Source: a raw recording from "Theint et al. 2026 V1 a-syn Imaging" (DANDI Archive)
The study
Lewy body dementias involve alpha-synuclein aggregates in cortical neurons and impaired visual perception. The authors injected primary visual cortex (V1) of Thy1-jRGECO1a mice with alpha-synuclein pre-formed fibrils, which seed aggregates, or a control solution, and imaged the awake mice through a cranial window over the following months, at rest and during visual stimulation.

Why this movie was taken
It is one of many recordings made to measure neuronal activity after injection. Mouse 307, awake and head-fixed, faces a black screen 1 month after injection (session 1mpi-spont-02); no grating is shown. The file does not say which injection it received. Two-photon imaging, upper layers of V1, of the red calcium indicator jRGECO1a, brighter when neurons and their processes fire; aggregates are not reported. Left: fluorescence, fixed contrast. Right: same field, dF/F above each pixel's 30th percentile, black 0% to white +62%; faint flickering grain is photon noise. Pixels 1.1 µm. An excerpt of 59.6 s, 150 frames 0.4 s apart, each averaging 4 raw frames (10 Hz), so fast events are blurred. Frames were rigidly aligned; motion in depth remains, and bleaching is not corrected. The picture may be rotated or mirrored.

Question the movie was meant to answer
Without visual stimulation, which cells or processes change in calcium signal, when, how often, and how are these changes distributed across the field?

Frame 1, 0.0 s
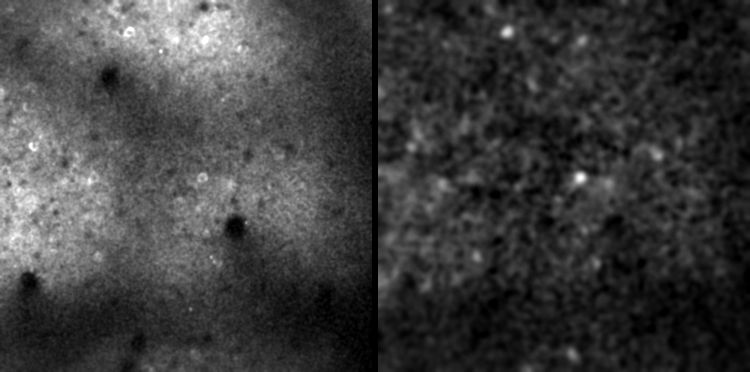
This is the upper cortex of V1 in an awake mouse. Thy1 drives jRGECO1a mainly in excitatory pyramidal neurons (PMC6181368), whose cell bodies lie in a dense mesh of dendrites and axons, the neuropil. A few somata stand out as small rings because the indicator fills the cytoplasm but is largely kept out of the nucleus. The neuropil gives the grainy glow between them, and a few fixed bright specks are probably indicator held in lysosomes, which does not respond to calcium (PMC4846379). The round dark gaps are probably penetrating vessels, and the broad dim bands are probably shadows of surface vessels, so weak signal there need not mean silent tissue.

When a neuron spikes, voltage-gated channels admit calcium and jRGECO1a brightens, then dims as calcium is cleared; in other Thy1-jRGECO1a mice half the signal was gone 0.1 to 0.2 s after a response (PMC6181368). With no grating, activity should come from recurrent, thalamic and arousal-related input. The experiment asks whether seeded alpha-synuclein alters that firing, but this animal's injection is unknown.

The ringed neuron just above the central vessel has the strongest calcium rise, and a second ringed soma in the bright upper patch is also clearly elevated. Several others, including a bright ringed cell in the lateral patch, are only slightly above baseline. The neuropil is raised too, so a weak shared signal may be present, though bleaching over the recording makes any early glow look stronger. Few somata rise with it, so this is not a population-wide burst.

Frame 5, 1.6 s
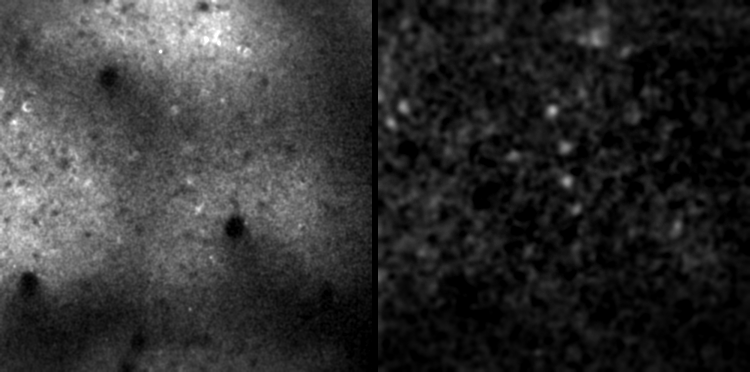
Activity passes from one small set of neurons to another, as expected if individual pyramidal cells fire brief, loosely timed bursts. The ringed cell above the central vessel stays high at 0.4 s, when an immediate neighbour joins it. The ringed cell has faded by 0.8 s, but the neighbour is still up then, dips at 1.2 s and is up again at 1.6 s, so it probably fires more than once. A cell beyond that vessel, on the side away from the lateral patch, peaks at 0.8 s and is weak by 1.2 s. Such short rises fit a few spikes followed by calcium clearance. By contrast, a soma between the upper and central vessels stays elevated from 0.8 to 1.6 s, probably through repeated firing.

By 1.6 s several scattered somata are modestly active, along with a small patch of cells or neuropil in the bright upper region. Meanwhile, the neuropil has dimmed across much of the field. Reduced common input could explain the dimming, though slight depth motion could too. The vessels hold their positions and cells brighten at different times, which favours firing for the cellular events.

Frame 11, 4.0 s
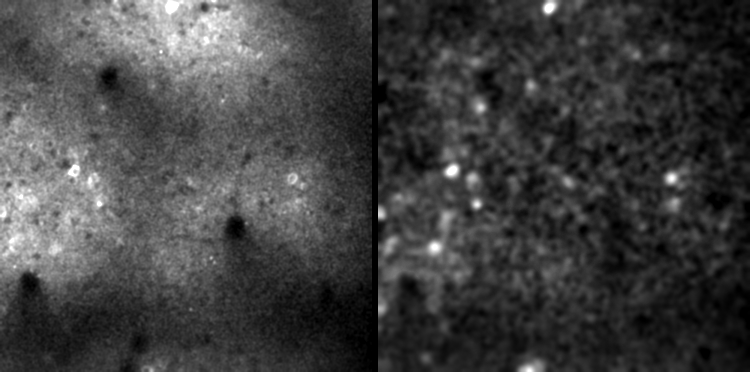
The network passes through a brief lull and then becomes more active, with several pyramidal neurons now rising together above a recovering neuropil signal. The ringed cell in the lateral patch, only modestly active before, peaks at 2.0 s, drops sharply by 2.4 s and is near baseline at 2.8 s, when almost the whole field is quiet. From 3.2 s the neuropil brightens, and by 4.0 s strong calcium rises mark several somata in the lateral patch, one at the far edge of the bright upper patch, and one inside the dim lower band, confirming that shadowed tissue holds active cells.

This looks like shared input raising excitability, with each cell firing on its own schedule: of two touching somata active at 3.6 s, one strengthens by 4.0 s while the other fades. A ringed neuron across the central vessel from the lateral patch fires at 2.0 s, falls silent, then fires again from 3.2 s. Arousal could drive the shared component, but behaviour is not shown, and slight depth motion may contribute to the diffuse change.

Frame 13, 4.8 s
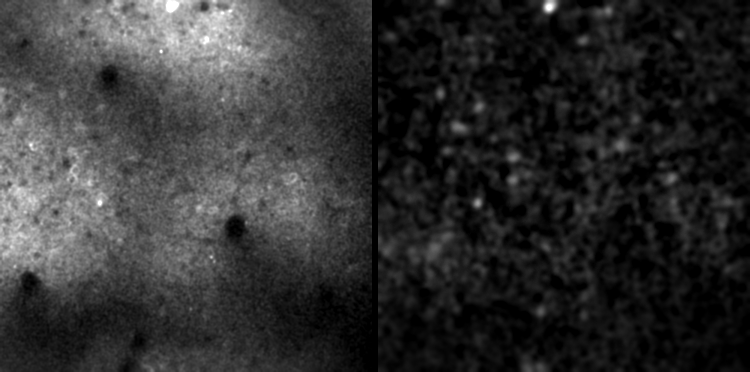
The shared active episode ends within about 0.8 s, and both the pyramidal somata and the neuropil fall back toward baseline. The strongest cells of the lateral patch fade sharply by 4.4 s, when the ringed neuron across the central vessel has lost about half its signal; the larger part of the neuropil drop follows by 4.8 s. A decline this fast fits spiking that has largely stopped while calcium is cleared, probably because the common excitatory drive ended or inhibition curtailed it.

The shutdown is uneven. The soma at the far edge of the bright upper patch stays strongly elevated throughout, suggesting continued firing. A small compact profile in the lateral patch holds its level to 4.4 s before declining, and the cell in the dim lower band is still high at 4.4 s but back near baseline by 4.8 s.

The vessels and cell outlines look alike before and after the drop, so tissue movement is not needed to explain it.

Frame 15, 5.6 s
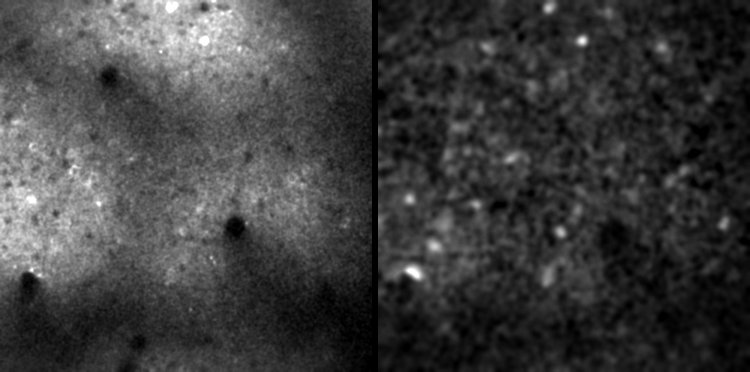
A second, weaker episode starts within about half a second of the shutdown, and it recruits a partly different set of neurons. The neuropil is already recovering at 5.2 s, most clearly in the lateral patch. By 5.6 s compact, soma-sized calcium rises mark two cells in that patch, one of which also took part in the first episode, and one beside the central vessel. Renewed shared input could bring some new cells to threshold because each has its own connections and recent spiking history.

A soma inside the bright upper patch climbs steadily, while its neighbour at the patch edge drops sharply by 5.2 s and only partly recovers, so its prolonged firing has eased. The small compact profile in the lateral patch dips at 5.2 s and rises again with the neuropil at 5.6 s.

The strongest rise is a crescent on the rim of the lower lateral vessel, growing from 5.2 s to roughly 70% above its resting level. In fluorescence it forms most of a soma-sized ring pressed against the wall, while the vessel's outline holds its place. An active neuron beside the vessel is therefore more likely than a shift of the vessel's edge.

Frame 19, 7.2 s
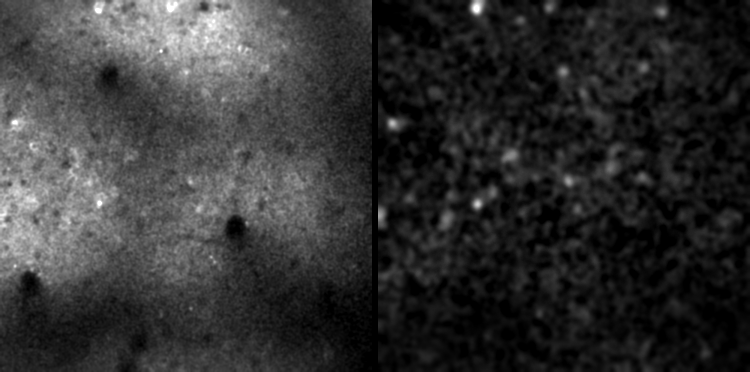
The second shared episode crests near 6.0 s and then gives way to scattered, cell-by-cell firing. Neuropil signal is broadest at 6.0 s and has largely subsided by 7.2 s, probably because common synaptic drive has waned, yet individual pyramidal cells keep switching on. Two touching somata in the lateral patch rise at 6.0 s and fade by 6.4 s. They are the pair seen at 3.6 s, but now the upper one leads, so the two do not fire as a unit. A ringed neuron across the central vessel strengthens from 6.0 to 6.4 s, then collapses by 6.8 s, consistent with a short burst followed by calcium clearance.

The soma at the edge of the bright upper patch recovers strongly at 6.4 to 6.8 s, then quiets. Another soma along that edge, about 80 µm away, is high at 6.4 s, weak at 6.8 s and high again at 7.2 s, suggesting two bursts. At 7.2 s a cell at the lateral patch's outer edge and the small compact profile also rise, despite the quiet neuropil.

The crescent on the vessel rim peaks at 5.6 s, before the neuropil crest, and declines through 6.8 s. That order and the steady vessel outline fit an active cell better than a moving wall.

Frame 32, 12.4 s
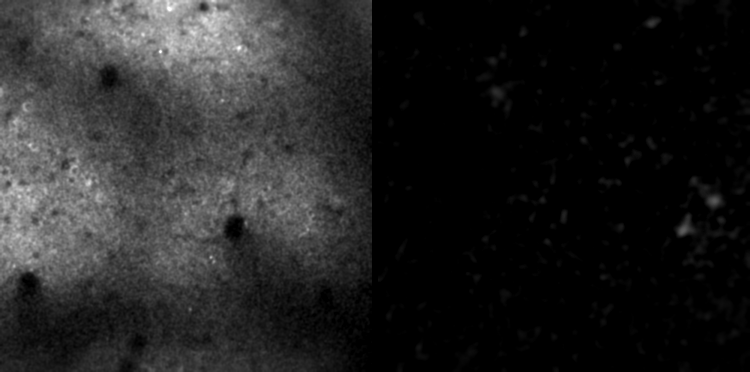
Pyramidal neurons keep firing in small, changing groups, interrupted by two field-wide dips in neuropil signal at 9.6 and 12.0 to 12.4 s. A ringed cell in the lateral patch leads weakly at 8.0 s. By 8.4 to 8.8 s the neuropil has recovered and scattered somata are active, including one at that patch's lower margin. At 10.0 s, before the neuropil has recovered from the first dip, a soma beyond the central vessel is already near the top of the scale, and it stays there through 10.8 s. The lower-margin cell climbs over the same time, and at 10.8 s a patch-mate and a soma between the patch and central vessel flare too. All four fade by 11.6 s as a dimmer, more widespread set takes over.

The dips look total only because the activity map shows rises alone; fluorescence itself falls about 10 to 13%. The same vessels, dark nuclei and cell outlines stay in view and the calcium-insensitive specks keep their brightness, so loss of focus is unlikely to be the main cause. A brief shared pause in axonal and dendritic activity could produce such a fall, given how fast this indicator decays. The soma at the upper patch's edge shows through both dips, at 9.6 and 12.0 s, probably still firing.

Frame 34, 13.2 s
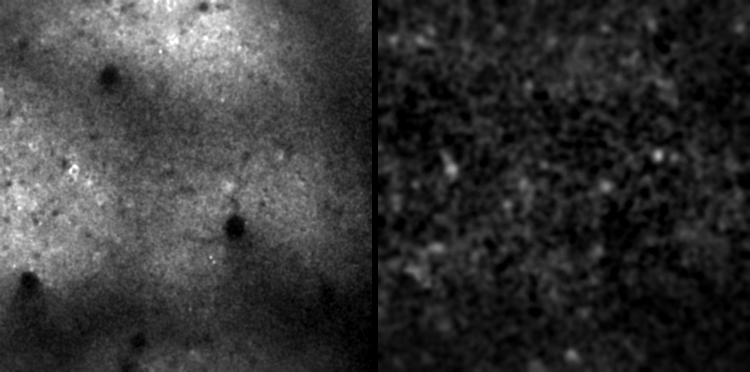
The neuropil signal returns over about 0.8 s after the dip, and only a few pyramidal neurons rise with it. Fluorescence climbs by about 12% between 12.4 and 13.2 s in every region, slightly sooner around and beyond the central vessel than in the lateral patch. The lateral patch's ringed outlines are dim but in place at the bottom of the dip, so their recovery fits returning calcium signal better than tissue sliding back into focus. Resumed common input is a likely cause, though a slight depth shift could add to the uneven timing.

Against this weak neuropil background, a few compact rises suggest sparse firing. At 13.2 s these include a ringed soma in the lateral patch with a short extension, which is probably its touching neighbour, a soma close above the central vessel's rim (not the ringed cell that fired at 0 s), and a soma farther beyond that vessel. A cell in the dim lower band is up at both 12.8 and 13.2 s, making activity there more convincing. Signal also returns at the neuron on the rim of the lower lateral vessel.

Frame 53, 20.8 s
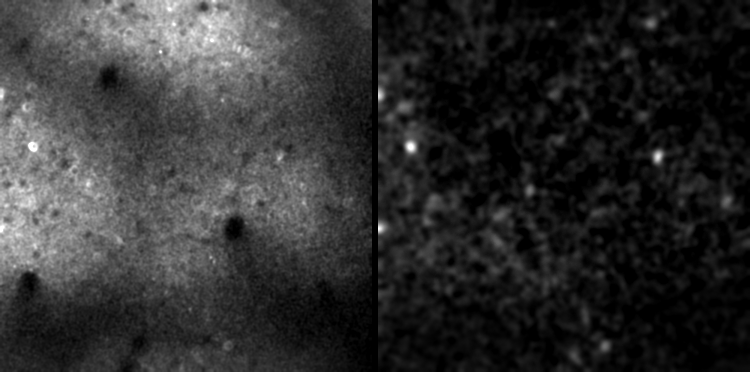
The network stays in sparse firing, with small groups of pyramidal neurons taking turns and only one modest shared rise. The lateral patch's ringed soma, already up at 13.2 s, reaches the top of the scale at 13.6 s and is still moderately elevated at 14.4 s. A soma at the far edge of the bright upper patch is up from 14.4 to 16.8 s and not at 18.4 s, suggesting sustained or repeated spiking. The neuropil lifts slightly at 15.6 s along with several scattered somata, including one between the upper and central vessels and one in the dim lower band. At 16.8 s a weak diffuse glow remains but most of those cells have faded, as if common input outlasted their bursts.

One lateral-patch cell is active at 15.6 s, low at 16.8 s, active again at 18.4 s and once more at 20.4 s, so it probably fired at least three times. The field is nearly quiet at 18.8 to 19.2 s, apart from cells at the lateral patch's outer border. Then a different ringed soma there shows the strongest rise at 20.8 s, with two cells at the outer edge. The soma beyond the central vessel also returns, supporting genuine firing at 13.2 s.

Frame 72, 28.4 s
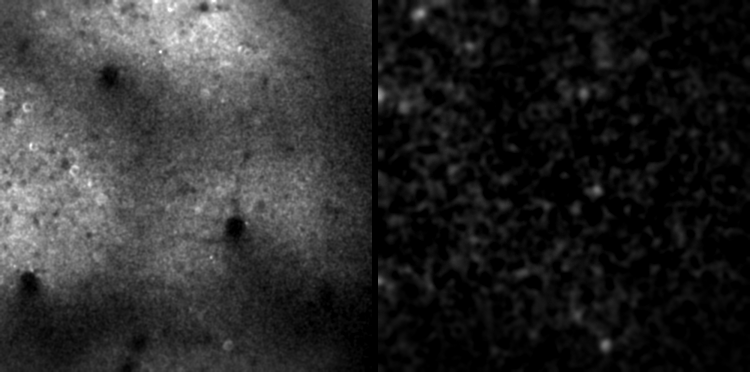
The network returns to sparse firing after a third field-wide dip, with single pyramidal neurons bursting at separate times. At 22.0 s fluorescence drops by about 11% within 0.4 s across the whole field and is back by 22.8 s. The vessels, dark nuclei and specks look unchanged, so a brief lull in neuropil activity is more likely than loss of focus. A ringed cell at the lateral patch's lower margin, already up at 21.6 s, stays brighter than its surroundings through the dip, so local signal outlasts the shared one.

From 23.2 s the neuropil recovers modestly. A soma at the lateral patch's inner edge is up and is stronger at 24.8 s, but not at 26.0 s, consistent with sustained or repeated spiking; the patch's familiar ringed soma flares beside it at 25.2 s. A ringed cell beyond the central vessel rises at 26.0 s and peaks at 26.4 s. The lateral-patch soma that was strongest at 20.8 s, quiet at 23.2 and 24.8 s, stays at the top of the scale at 27.2 to 27.6 s and fades by 28.4 s, so it probably bursts repeatedly.

The dim lower band holds at least two active neighbours here: one up at 20.8 and 28.4 s, another at 23.2 s.

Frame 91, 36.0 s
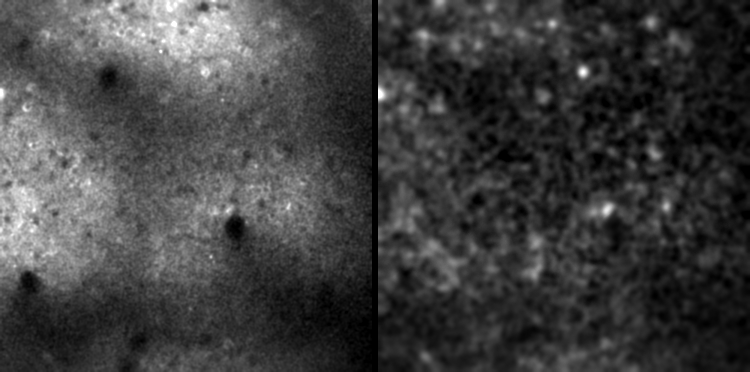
The network goes from sparse firing through a longer neuropil lull and then a slow return, before an abrupt broad rise at 36.0 s. At 29.2 s the crescent on the lower lateral vessel's rim flares into a complete soma-sized ring, about 75% above rest, and falls to a third of that by 29.6 s. The vessel's outline stays put and the neuropil is only modestly raised, so this is most likely a neuron against the vessel firing a short burst. At 29.6 s two ringed somata in the lateral patch are also active.

From 30.8 to 31.6 s fluorescence sits about 7% low across the field with the same structures in view. A compact profile below the central vessel stands out at 32.0 s, a lateral-patch soma at 32.8 s, and a cell at the field's border at 33.6 s. By 34.8 s neuropil and many somata rise together, including a cluster at the upper patch's edge and a strong cell beyond the central vessel.

At 36.0 s the neuropil jumps by a further 7% in one step, especially in the lateral patch. Those cells have faded and others are up, including one on the central vessel's upper rim. But between 34.8 and 36.0 s the lateral patch's ringed soma disappears and a different ring appears, so the tissue has shifted in depth and refocusing may account for part of this jump.

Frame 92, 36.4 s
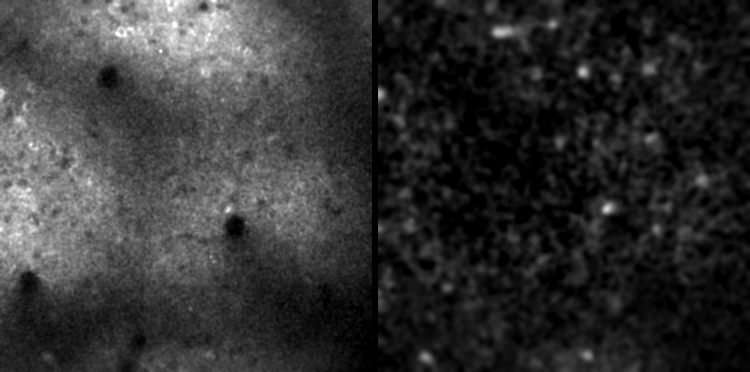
The broad neuropil signal collapses within 0.4 s while the imaged plane stays much as it was at 36.0 s, so this fall probably reflects waning activity rather than tissue movement. Diffuse fluorescence drops by about 8% in the lateral patch and about 7% in the tissue between it and the central vessel, and by only 2 to 4% in the upper patch and farther out. The vessels and most cell outlines seen 0.4 s earlier remain recognisable. Neuropil loses signal quickly once synaptic and axonal firing eases, so the end of a common input would fit.

Local activity outlasts the drop. The soma on the central vessel's upper rim stays high, consistent with continued spiking or calcium still being cleared. The soma at the lower edge of the bright upper patch and the cell at the field's border both dim. Two neighbouring ringed cells within the upper patch brighten, and two separate cells in the dim lower band stand out; these probably fired on their own schedule, against the general decline.

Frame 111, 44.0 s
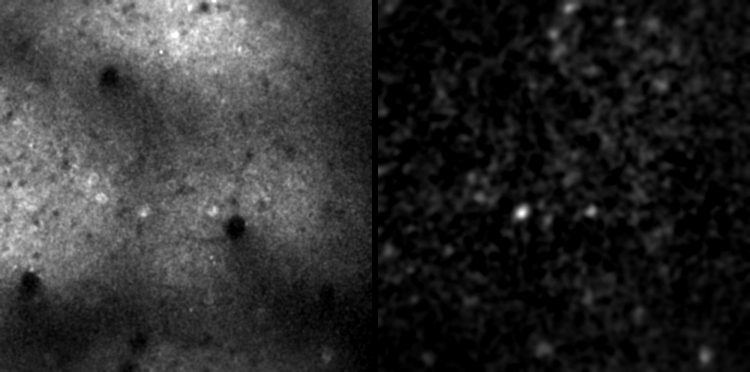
Pyramidal neurons return to sparse, alternating firing over a neuropil signal that sinks at 38.8 s, stays low through 41.6 s, and dips sharply at 42.4 s. At 37.6 s activity sits mainly in and below the bright upper patch: one member of its ringed pair, one beside the upper vessel and two below the patch. By 38.8 s most are weak, and a few compact spots remain.

Recovery brings different cells. One in the upper patch leads at 40.0 s, and at 41.6 s a lateral-patch soma and a cell beside the central vessel rise. The latter peaks at 42.0 s, about 50% above rest. At 42.4 s fluorescence falls by almost 12% across the field; the cell falls with it but keeps some contrast over its surroundings, and it is up again by 43.6 s. Vessels and dark nuclei look unchanged, so it probably burst twice around a brief shared lull, rather than leaving focus.

A soma between the lateral patch and central vessel climbs from 43.6 s and gives the strongest rise at 44.0 s. It stands out against weak neuropil, which favours its own burst over shared drive. Another lower-band cell, faint at 41.6 s, is clearer now.

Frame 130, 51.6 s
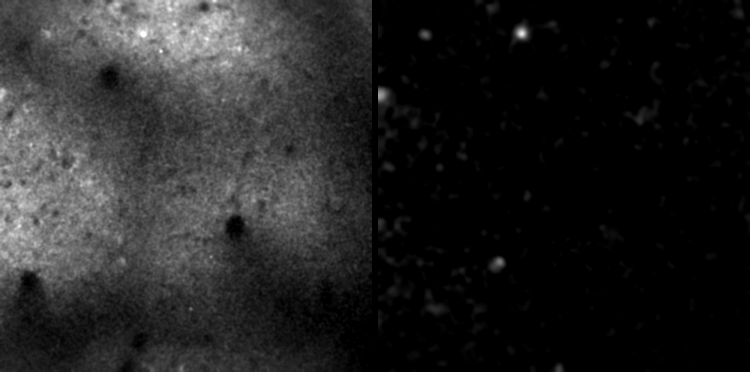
The pyramidal neurons keep taking turns, and a soma at the lateral patch's inner edge now produces one of the strongest calcium rises so far. It is only weakly up at 44.0 s, but at 46.0 s it leaps to more than 50% above rest while the surrounding neuropil is at its floor, and it stays there at 46.4 s as patch-mates and the neuropil rise more modestly. It halves by 46.8 s and is at baseline by 47.2 s. A strong burst beginning before any shared rise, then clearance, fits this well.

The soma between this patch and the central vessel dips at 44.4 s, rises again at 44.8 s and fades by 46.0 s, so it probably burst twice. From 47.2 to 49.2 s the neuropil stays low for about 2 s, the longest lull so far. Two neighbours below the bright upper patch rise together at 49.2 s and are gone by 50.4 s, when neuropil recovers and two cells at the lateral patch's outer border are bright. A soma in the upper patch is up at 44.8 to 45.2 s and 50.4 s but not between, suggesting separate bursts.

Fluorescence falls by about 9% from 50.4 to 51.6 s. A different upper-patch soma rises strongly against that dark background, probably firing.

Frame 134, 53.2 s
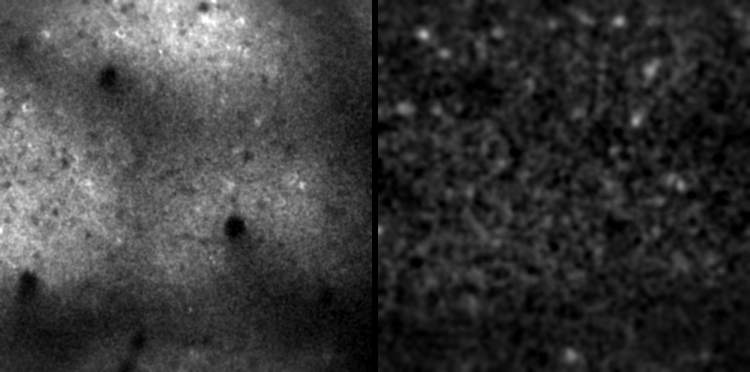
Different pyramidal somata brighten in turn before a weak, even neuropil signal spreads across most of the field. The upper-patch soma that stood out in the dip is highest at 52.0 s, when a close neighbour joins it, and both are largely gone by 52.4 s. A cell on the lateral patch's upper rim is strong at 52.0 and 52.4 s and weak by 52.8 s, while a soma beyond the upper patch, toward the central vessel, rises at 52.4 s, peaks at 52.8 s and eases by 53.2 s. One of the upper patch's ringed pair also flares at 52.8 s. Rises of this length fit short spike bursts followed by calcium clearance.

The tissue is probably also displaced in depth through this period. The lateral patch's familiar ringed soma is not visible, its touching neighbour is faint, and some of the fixed specks dim, although vessels stay put. Such a shift could bring other cells into focus one after another and mimic sequential firing, so the order of these events is uncertain. By 53.2 s most somatic signals are modest and the diffuse glow has no patchy focus. Returning synaptic input, refocusing, or both would explain it better than a strong population event.

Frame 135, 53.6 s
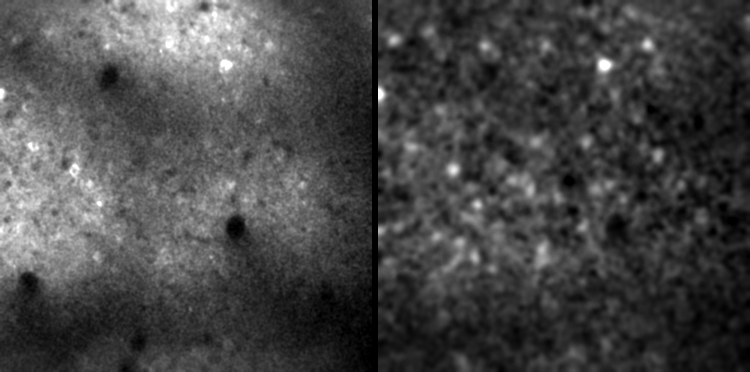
A brightening that has been growing for about a second becomes a broad episode at 53.6 s, and a largely different set of pyramidal neurons leads it. A soma at the lower edge of the bright upper patch goes from near baseline to the top of the scale, and a cell at the field's border beside the lateral patch also rises strongly. Jumps this large in single compact cells most likely reflect spike bursts. A ringed soma in the lateral patch and a smaller patch-mate rise more moderately.

Neuropil brightens most in the lateral patch and the tissue toward the central vessel, by 8 to 10% in 0.4 s, but also by about 6% in the upper patch and in the dim lower band, whose low light makes the change hard to see. Around and beyond the central vessel it gains only about 2%. Regional synaptic input could do this. However, the lateral patch's ringed somata come back into view at the same moment and the cell pattern changes more than at any earlier step, so a tilted shift in depth probably contributes.

Meanwhile, the cells modestly active at 53.2 s beyond the upper patch, across the central vessel and in the lower band mostly fade, consistent with turnover of firing, refocusing, or both.

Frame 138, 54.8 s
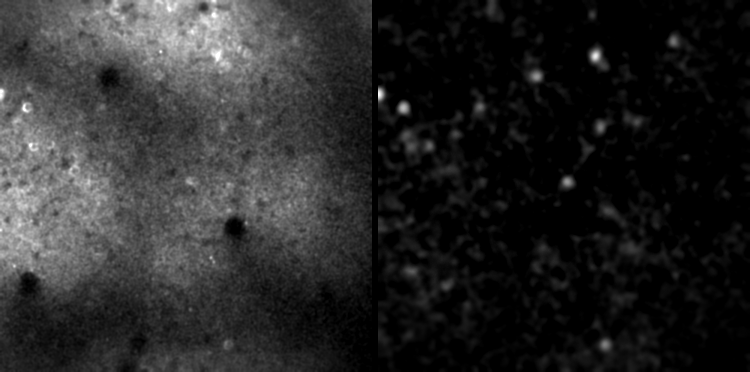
The shared episode peaks in individual neurons at 54.0 s, as the neuropil is already easing, and then breaks down, with neuropil falling by about 10% across the field between 54.4 and 54.8 s. At 54.0 s the lateral patch's ringed soma strengthens, a cell at that patch's lower margin, already rising at 53.6 s, reaches the top of the scale, and a soma between the upper patch and central vessel joins. All three are much weaker by 54.4 s, consistent with short bursts followed by calcium clearance. A different group then rises, led by a ringed cell at the lateral patch's upper margin, still elevated at 54.8 s.

The border cell stays high throughout, probably through repeated spiking. At the upper patch's lower edge, the leading soma fades and an adjacent one replaces it. A lower-band cell and one above the central vessel also stand out against the dark neuropil.

Waning synaptic drive could explain much of the collapse. The neighbour switch and changing rings at 54.4 s suggest some depth movement too, which might mimic turnover of firing.

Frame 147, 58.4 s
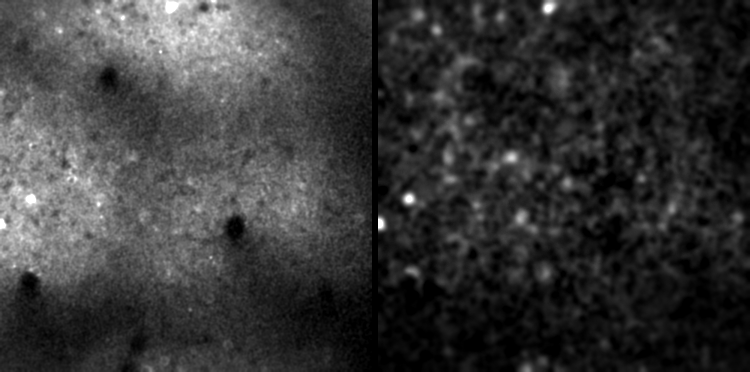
The neuropil sinks to its lowest level so far at 55.6 s, almost a fifth below 54.4 s, then a largely new set of pyramidal neurons fires, with several members sustained rather than brief. At 55.2 s almost only the lateral-patch border cell and one soma inward of that patch remain above baseline. The fall is spread over more than a second and the cell pattern also changes somewhat on the way down, so both waning drive and the tissue settling back in depth may contribute. By 56.0 s signal returns first around the central vessel, while the bright patches stay low.

By 56.8 s many somata are up. One at the upper patch's outer edge and a second border cell beside the lateral patch stay strong through 58.4 s, probably through repeated spiking. Between that patch and the central vessel, one of two neighbours leads, both are active at 57.2 s, then the other dominates. A cell beyond the vessel peaks at 57.6 s and fades, and a lateral-patch soma newly reaches the top of the scale at 58.4 s; both look like bursts.

The ring on the lower lateral vessel's rim flares at 56.4 to 56.8 s and is much weaker at 57.2 s, as in its earlier bursts, which again fits a neuron beside the vessel. Neuropil is then broadly raised at 58.4 s, perhaps by shared input.

